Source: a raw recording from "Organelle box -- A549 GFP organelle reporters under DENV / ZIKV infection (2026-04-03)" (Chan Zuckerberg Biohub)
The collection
Live A549 human lung adenocarcinoma cells, each well carrying one GFP-tagged organelle marker, were imaged in 3D every 6 h on a spinning-disk confocal in two uninfected wells, a Dengue-virus well and a Zika-virus well, to record organelles under these conditions.

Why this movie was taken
It is one of several fields from Zika well D4; companion movies with the same marker show Dengue (C4) and uninfected (A4, B4) wells. Left panel: GFP-tagged RPL36, a ribosome marker, as the archive's maximum projection, which may not span the cells' whole depth; gamma 0.7, and the brightest parts can saturate. Right panel: label-free phase of the same field, one plane. 0.352 µm per pixel. Only 4 frames, at 0, 6, 12 and 18 h after the first frame; filming began a few hours after virus was added (exact time and dose not given). No channel reports which cells are infected. Cells can move, divide or detach unseen between frames. There is no correction for bleaching, drift or focus. Fields of one well may overlap and are not independent replicates. The field was not chosen for what it shows.

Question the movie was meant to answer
Do the distribution and brightness of GFP-RPL36, and the shape and number of the cells, change or stay the same over 18 h in a Zika-virus-exposed well, and does this differ from uninfected wells?

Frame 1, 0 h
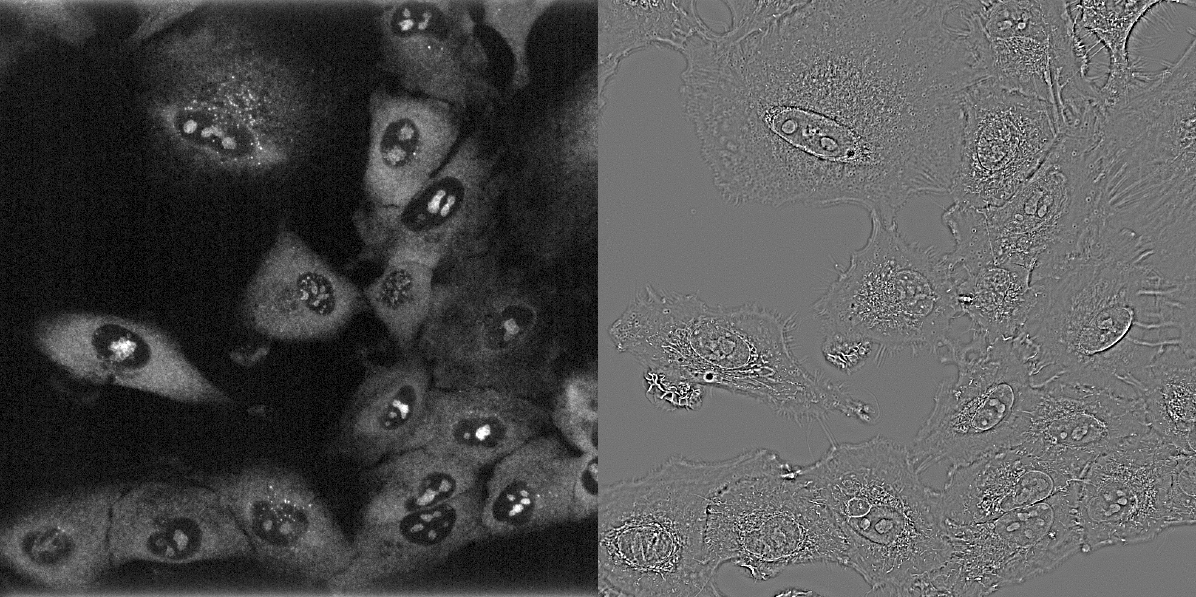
These A549 lung epithelial cells show both ends of the ribosome's life through GFP-RPL36, a protein of the large subunit. Ribosomal proteins made in the cytoplasm are imported to nucleoli, assembled with new rRNA, and exported as subunits for translation. The marker accordingly fills the cytoplasm, concentrates in nucleoli and leaves the nucleoplasm dark, although it cannot separate ribosomes from any unassembled protein. Zika virus depends on host ribosomes, working at ER membranes, to make its polyprotein, so the experiment asks whether exposure alters this distribution or the cells themselves.

A few hours after virus addition, most cells are spread and attached, and most nuclei hold one to a few compact nucleoli, so ribosome production looks largely intact. Marker level varies between neighbours, probably from unequal expression and cell thickness. Two adjacent cells, touching at a narrow point, instead carry many small nucleolar bodies. They are probably recent daughters rebuilding nucleoli after mitosis, though nucleolar stress could also fragment them. The very large, flat cell has bright puncta around its nucleus, possibly lysosomes or marker aggregates. Nothing here identifies infected cells, and this is already a post-exposure state, so it is no uninfected baseline.

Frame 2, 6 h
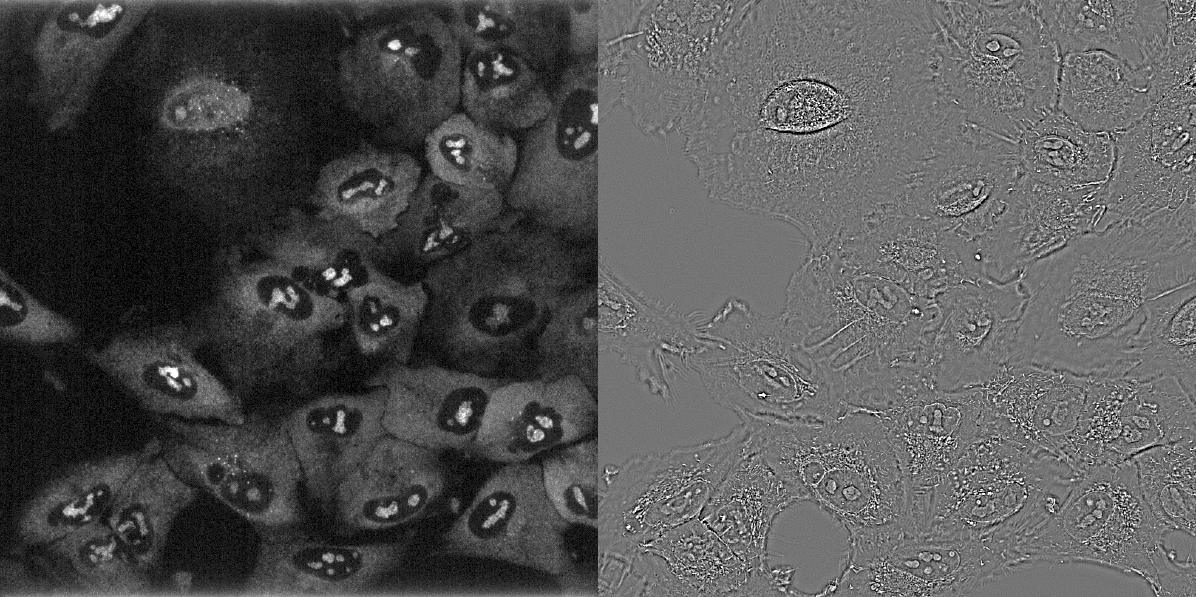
The cells remain attached and spread further, with ribosome production apparently active. About 27 nuclei are visible against about 18 before, and bare substrate falls from about a fifth to about an eighth of the field, probably through a mix of division and migration, though no division was caught. GFP-RPL36 still fills the cytoplasm, and many nucleoli are bright and irregular or branched, a form common in cells making rRNA actively; new arrivals and changes in focus prevent calling this a rise within individual cells.

Around the earlier pair's position, most nuclei now hold a few large nucleoli, favouring post-mitotic rebuilding over lasting stress, if these are the same cells. Nuclear outline is the new change. At least four nuclei are now lobed, bent or accompanied by separate marker-free bodies: one in the centre is divided into several rounded lobes, and others near it, toward the top and toward the right are bent, scalloped or split. None was obviously lobed before. Faulty mitosis or cytoskeletal force on the nucleus could do this. One lower cell keeps its puncta, two dim, round nucleoli and a small round body against its nucleus, probably a micronucleus, which phase already outlined at 0 h.

In the giant cell the marker now covers the nucleus, its puncta lie across it, and only one nucleolus stands out clearly. Perinuclear cytoplasm lying over the nucleus probably explains this; leakage through a damaged envelope is possible. One cell cannot be tied to Zika.

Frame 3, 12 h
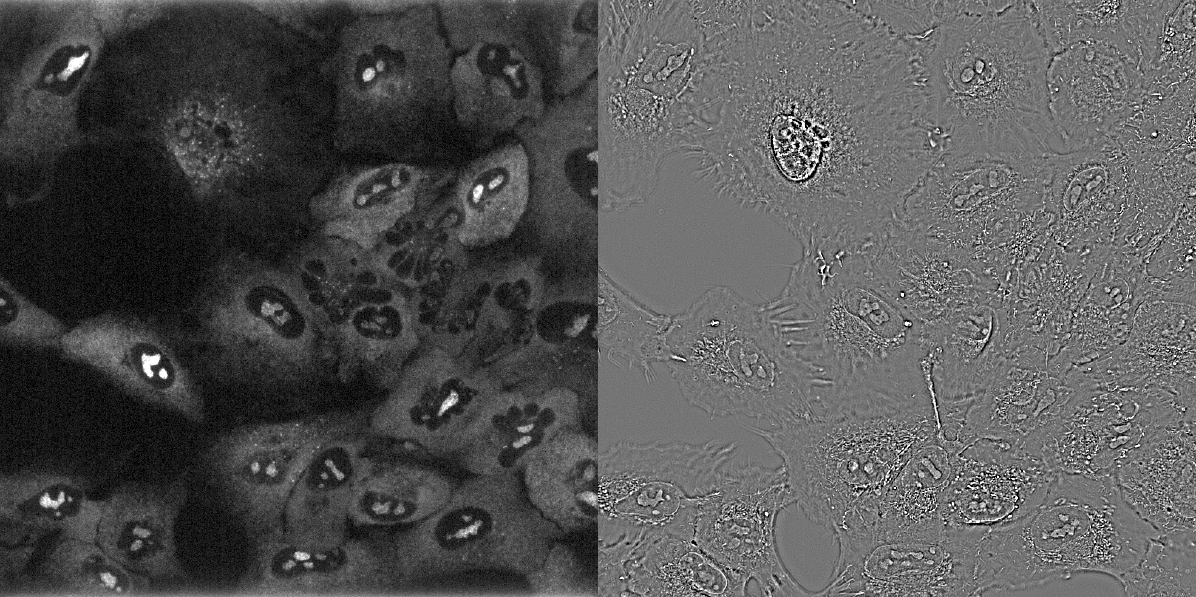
Nuclear architecture is breaking up in a cluster of central cells, while most of their neighbours keep ordinary nuclei with bright GFP-RPL36 nucleoli. The clustered cells now contain many rounded compartments that exclude the marker, some arranged like petals around a common centre where phase shows organelles crowded together. Several hold small, dim nucleolar bodies and lack the sharp refractile borders expected of large vacuoles, so many are probably nuclear lobes or micronuclei. This extends a change already present at 6 h in at least four nuclei; milder lobing persists toward the top and right and also affects a cell just below the cluster.

Faulty mitosis could cause this, as could cytoskeletal forces on the nuclear envelope. In other work, Zika virus gathers the ER into a compartment beside the nucleus, organised by microtubules, and dents the nucleus into a bean shape by about a day (PMC8699624); in A549 cells its replication vesicles cluster at the microtubule-organising centre (PMC13288479). That could fit petals around a centre, but those nuclei were bent rather than fragmented, and no infection marker tests it here.

The giant cell stays flat and has neither rounded nor divided, so mitosis is unlikely. Its nucleus looks coarse and vacuolated in phase and puncta lie across it, yet one dim, round nucleolus is still visible. Overlying cytoplasm or nuclear damage could each blur the rest; this frame cannot decide.

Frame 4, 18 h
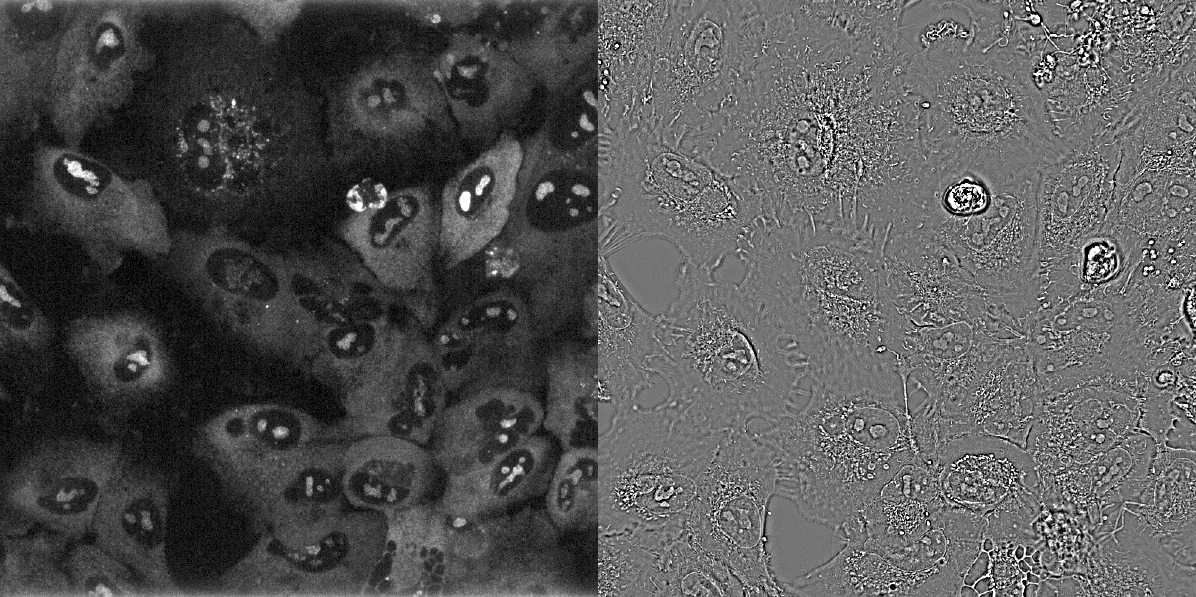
Some cells in the field are now dying, while most remain spread and keep GFP-RPL36 in their nucleoli. Two compact, strongly refractile bodies with dense marker clumps look like shrunken dead cells, and blebbed remains lie at the upper right. Near the lower edge, a cell now contains groups of rounded, marker-free compartments with refractile walls, forming a honeycomb in phase, more like cytoplasmic vacuoles than nuclear lobes. Zika infection of human myoblasts causes strong vacuolation with paraptosis-like death (PMC7508361), but nothing here shows that this cell is infected. Nor can the deaths be assigned to virus: in one study, wild-type A549 cultures given a low dose of Zika showed no virus-induced death at six days (PMC7349056).

The central cluster's petal pattern is less extensive, through rearrangement or loss of cells, while lobed nuclei persist nearby. Beside it, in probably the same cell as before, a nucleus has enlarged and its bright nucleolus has become faint and granular, falling from about 2.3 to 1.4 times the cytoplasmic signal, consistent with prophase or nucleolar stress.

The giant cell again shows a dark nucleoplasm with round nucleoli, beside gathered puncta, so its nucleus has survived and the earlier blurring was reversible, probably cytoplasm lying over it. Spreading and migrating cells have almost closed the gap, with bare substrate falling from about 9% to under 2% of the field.

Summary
GFP-RPL36 follows ribosome production: the protein enters nucleoli, joins new large subunits and leaves for translation in the cytoplasm. The marker shows where the protein sits, not how fast ribosomes are made or used. At 0 h, most of these A549 cells had bright nucleoli, dark nucleoplasm and a filled cytoplasm. Two touching cells had many small nucleolar bodies. By 6 h the field held more cells, and nuclei at that pair's position mostly had a few large nucleoli, which suits rebuilding after mitosis. At least four nuclei were by then lobed, bent or split. By 12 h, central cells contained clustered, rounded compartments excluding the marker; some held nucleoli and were probably nuclear lobes or micronuclei. By 18 h this pattern was less extensive, though lobed nuclei persisted, one cell was heavily vacuolated, and shrunken, probably dead cells had appeared. Most cells stayed spread with nucleolar marker, and bare substrate fell from about 20% of the field to under 2%. The giant cell remained attached; the marker blurred its nucleus at 6 and 12 h, but nucleoplasm and nucleoli were distinct again at 18 h.

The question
Partly. In this Zika-exposed field, the basic distribution of GFP-RPL36 persists in most cells from 0 to 18 h, and its mean brightness over cell-covered area stays within about 6% of the start. A subset changes: nuclei become lobed from 6 h, clearest at 12 h, and vacuolation and apparent death show at 18 h. Visible nuclei rise from about 18 to 27 between 0 and 6 h, with migration and division not separable, then change little. Four uninfected fields from wells A4 and B4 also keep nucleolar and cytoplasmic marker and fill their gaps, and their mean brightness ends 0 to about 20% above the start, but expression, thickness, focus and bleaching prevent a firm comparison. Multi-lobed or fragmented nuclei also occur there, in isolated cells of two fields, and one field has retracted, blebbed cells at 18 h. Neither lobing nor death is therefore unique to Zika exposure. What those controls lacked was a cluster of neighbouring cells with petal-like nuclei or a comparable honeycomb; one companion Zika field also lacked such a cluster. Whether Zika raises their frequency is unanswered: infected cells are unmarked, 0 h already follows exposure, and fields within a well are not independent.

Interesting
1. Petal-like nuclear lobes gather around common centres at 12 h, where organelles crowd together. Cytoskeletal pulling around a microtubule-organising centre, possibly with a viral compartment there, faulty mitosis or cell fusion could produce them. I am confident of the pattern, moderately that many compartments are nuclear, and unsure of cause, since single multi-lobed nuclei appear without virus. DNA, lamin, tubulin, membrane and viral-antigen staining, with imaging every few minutes, would separate these, alongside blinded counts in all wells.

2. One cell near the lower edge contains a honeycomb of marker-free vacuoles at 18 h. The compartments are clear; their ER origin and link to Zika are guesses. ER and endolysosomal markers plus viral NS3 or double-stranded RNA would test both.

3. A nucleus beside the central cluster loses strong nucleolar contrast between 12 and 18 h, becoming enlarged and granular. This may be prophase or nucleolar stress; I am moderately sure of the change, since identity across the gap is uncertain. Phospho-histone H3, fibrillarin and nascent-rRNA labelling, with faster tracking, would distinguish them.

